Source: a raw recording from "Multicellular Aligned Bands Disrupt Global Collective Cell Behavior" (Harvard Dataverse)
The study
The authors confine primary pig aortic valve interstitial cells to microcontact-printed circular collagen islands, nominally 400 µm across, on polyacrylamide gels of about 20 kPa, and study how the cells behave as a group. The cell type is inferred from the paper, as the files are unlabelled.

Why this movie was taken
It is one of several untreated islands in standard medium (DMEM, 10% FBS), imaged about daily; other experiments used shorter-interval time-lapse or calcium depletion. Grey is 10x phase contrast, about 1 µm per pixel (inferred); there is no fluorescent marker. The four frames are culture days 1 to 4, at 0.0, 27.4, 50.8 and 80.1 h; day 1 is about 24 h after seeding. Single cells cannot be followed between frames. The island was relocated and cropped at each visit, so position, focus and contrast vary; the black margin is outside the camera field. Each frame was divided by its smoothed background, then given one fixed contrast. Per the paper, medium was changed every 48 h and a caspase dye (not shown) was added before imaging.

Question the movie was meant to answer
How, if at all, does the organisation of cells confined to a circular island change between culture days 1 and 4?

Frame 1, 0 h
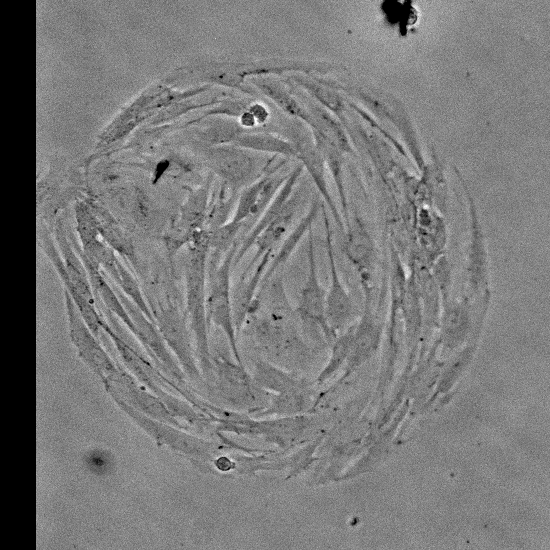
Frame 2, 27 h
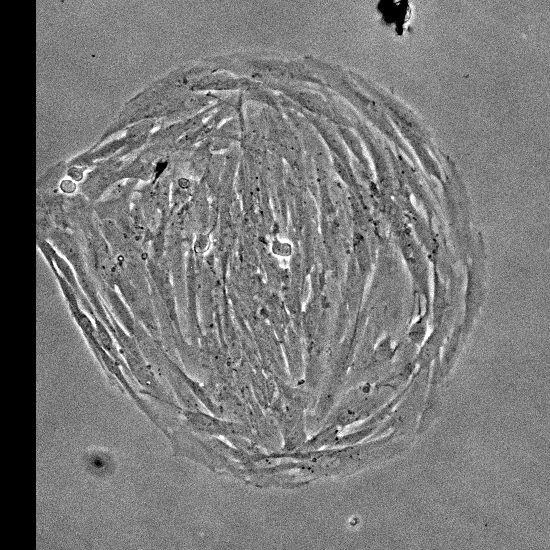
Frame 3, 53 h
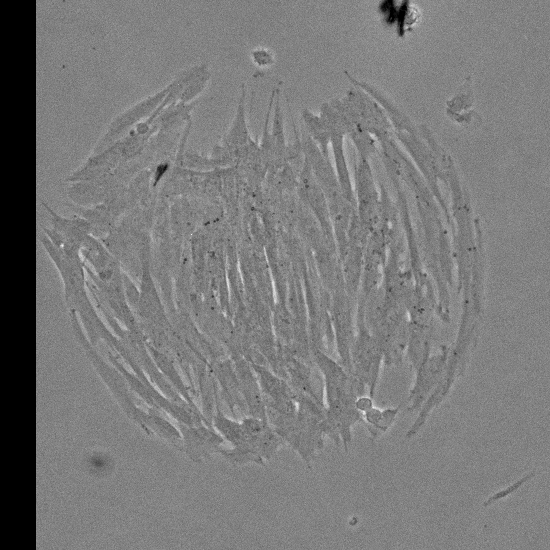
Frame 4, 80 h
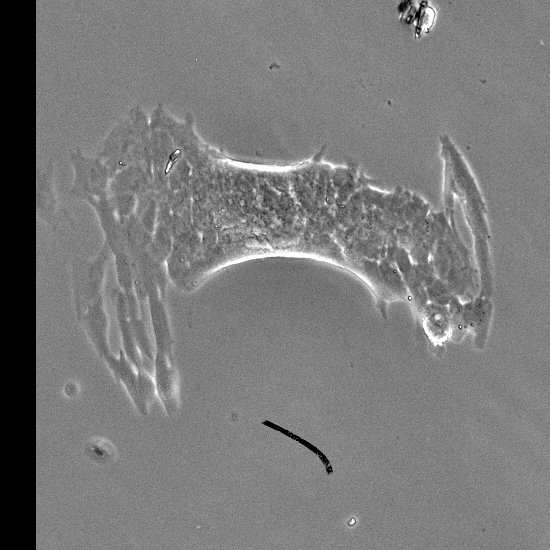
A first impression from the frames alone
Polar margin switches from cells along the rim to cells pointing at it; rim cells may have turned rather than been lost. Seen: at 27 h curved cells run along both polar rims. At 53 h these cells are largely gone, and both margins end in tapered processes that point across the old rim, parallel to the interior. Few bodies lie outside the disc. Inference: besides detaching and being washed away, some rim cells may have been recruited into the interior alignment, a change from tangential to perpendicular anchoring. In that case order at the rim is overruled by interior order before the sheet lets go. The medium change could have removed shed cells, so the lack of debris is weak evidence.

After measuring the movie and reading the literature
Cells along the rim give way at poles
On four small round islands of heart-valve cells, cells lying along the edge at two opposite ends became less common just inside the edge within a day, and in the island studied the edge layer there also opened up, leaving cell ends that point outward; whether any cell actually turned cannot be told from daily pictures.

What cannot be tested comes first: frames are a day apart, no cell can be followed, and there is no force or visible death marker. Whether rim cells turned, and why the rim opened, is therefore untested.

By day 2 this island's interior shares one direction while cells at its two poles lie along the edge, across that direction. The first reader saw the polar rim vanish by day 3, leaving tapered ends pointing outward. The loss is real at both poles: rim-parallel order drops and the margin retreats in narrow polar sectors but not on the two flanks measured, and lower contrast does not reproduce it. Two corrections apply. At the top it is a local gap: in a wider sector the median margin barely moves, and the remaining outer rim is still tangential. And the tapered ends do not pass the old rim. They stop at the inner face of the former rim bundle, where one strand already stood at right angles at 27 h. The simplest reading of this margin is uncovering, not turning.

One layer further in, direction does change. At 0.61-0.77 of the radius, rim-parallel order falls at 8 of 8 poles in 4 of 4 islands while flanks hardly change; the result survives changes of axis, weighting, contrast and centre, with 7 of 8 as the lowest count for any sector width. In island 28-2 a thick rim-parallel crescent becomes axial with little change in the median margin. Turning and replacement by other cells fit equally well. In 25-1 part of the fall is emptying.

Other numbers go against a simple story. In the next band outward the count is 7 of 8. From day 3 to day 4 the order partly returns at the bottom poles of 28-2 and 7-1. 28-2 also opens on a flank. That inner change precedes tearing is seen at one pole only, the top of 7-1.

Cropping, refocusing and background division differ between visits. They could shift fine texture but not produce the gaps; matched contrast and shifted centres leave the inner-zone result standing. The outermost band is less robust and carries no claim.

The nearest opened paper, PMC8478414, reports a circumferential-to-radial change at the edge of round fibroblast islands, with most tracked edge cells staying there. What is left as new is its restriction to two poles of an aligned interior, with opening of the margin. The source paper could not be opened and may describe this.

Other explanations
(a) Outermost rim cells turned to point outward. FOR: inner layers change direction without wholesale loss in 28-2. AGAINST in 25-1: the outer zone empties or stays tangential, and one perpendicular strand was there at 27 h. About 0.15 as main cause in 25-1; 0.35 that some inner rim cells turned.
(b) Replacement: axial interior cells extend, move or divide outward while rim cells move aside or leave. FOR: fits 4 of 4 islands. AGAINST: nothing direct; nothing direct for it either. About 0.45 for the inner layers.
(c) Rim arcs snap and recoil sideways. FOR: blunt arc ends and a compact granular patch right of the top gap. AGAINST: no cell identity. About 0.35 as a contribution.
(d) Death and wash-out at the medium change. FOR: few bodies remain, and a medium change could remove them. AGAINST: no direct evidence; no death marker shown. About 0.2 as main cause.
(e) Image artefact. AGAINST: registration, contrast-matching and centre-jitter controls. About 0.03.

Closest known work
Nearest: PMC8478414 (opened; Xie et al., eLife 2021). Rat embryonic fibroblasts on 344 um circles are circumferential at the edge at 24 h and radial at 48 h; most tracked boundary cells stayed on the periphery; contractility and cell-cell adhesion are required; on 5 kPa posts the monolayer condenses. SAME: tangential-to-perpendicular change at a circular edge. DIFFERS: there boundary cells in general on rigid substrate; here two poles of one interior axis, flanks kept, plus opening of the margin, in valve cells on about 20 kPa gel.
PMC13274700 (opened): detached fibroblast sheets contract most along their alignment. SAME: a possible mechanical reason for polar pull. DIFFERS: large sheets on PDMS.
PMC13469578 (abstract only): defects and hole formation in MDCK monolayers; epithelium, simulation.
PMC8767198 (abstract only): predicted defect positions in discs; no tearing or time course in the abstract.

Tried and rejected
- Whole-island texture mask: outline loose, merges debris and halos; areas not used.
- First outer-band order mixed bare ground with cells, and one pole rose (28-2, +0.64 to +0.79); replaced by radial profiles with texture energy.
- Outermost band (0.93-1.01 R): falls in 6-8 of 8, but median fell to 7 of 8 and minimum to 5 of 8 with centre jitter, and flanks of contrast-matched frames moved by up to 0.22 either way; no claim built on it.
- Wilcoxon on eight poles (p=0.008) treats paired poles as independent; not used as evidence beyond the count of 4 islands.
- 'Processes cross the old rim': rejected by overlay.
- 'Only loss, no change of direction': rejected as a general account by 28-2.
- Registration of the other islands: one speck each in 13-2 (shift 0.8, -1.6 px) and 28-2 (-3.0, 0.1 px) only; none tested in 7-1.
- Full text of the source paper: failed. Cell counts: nuclei not countable.

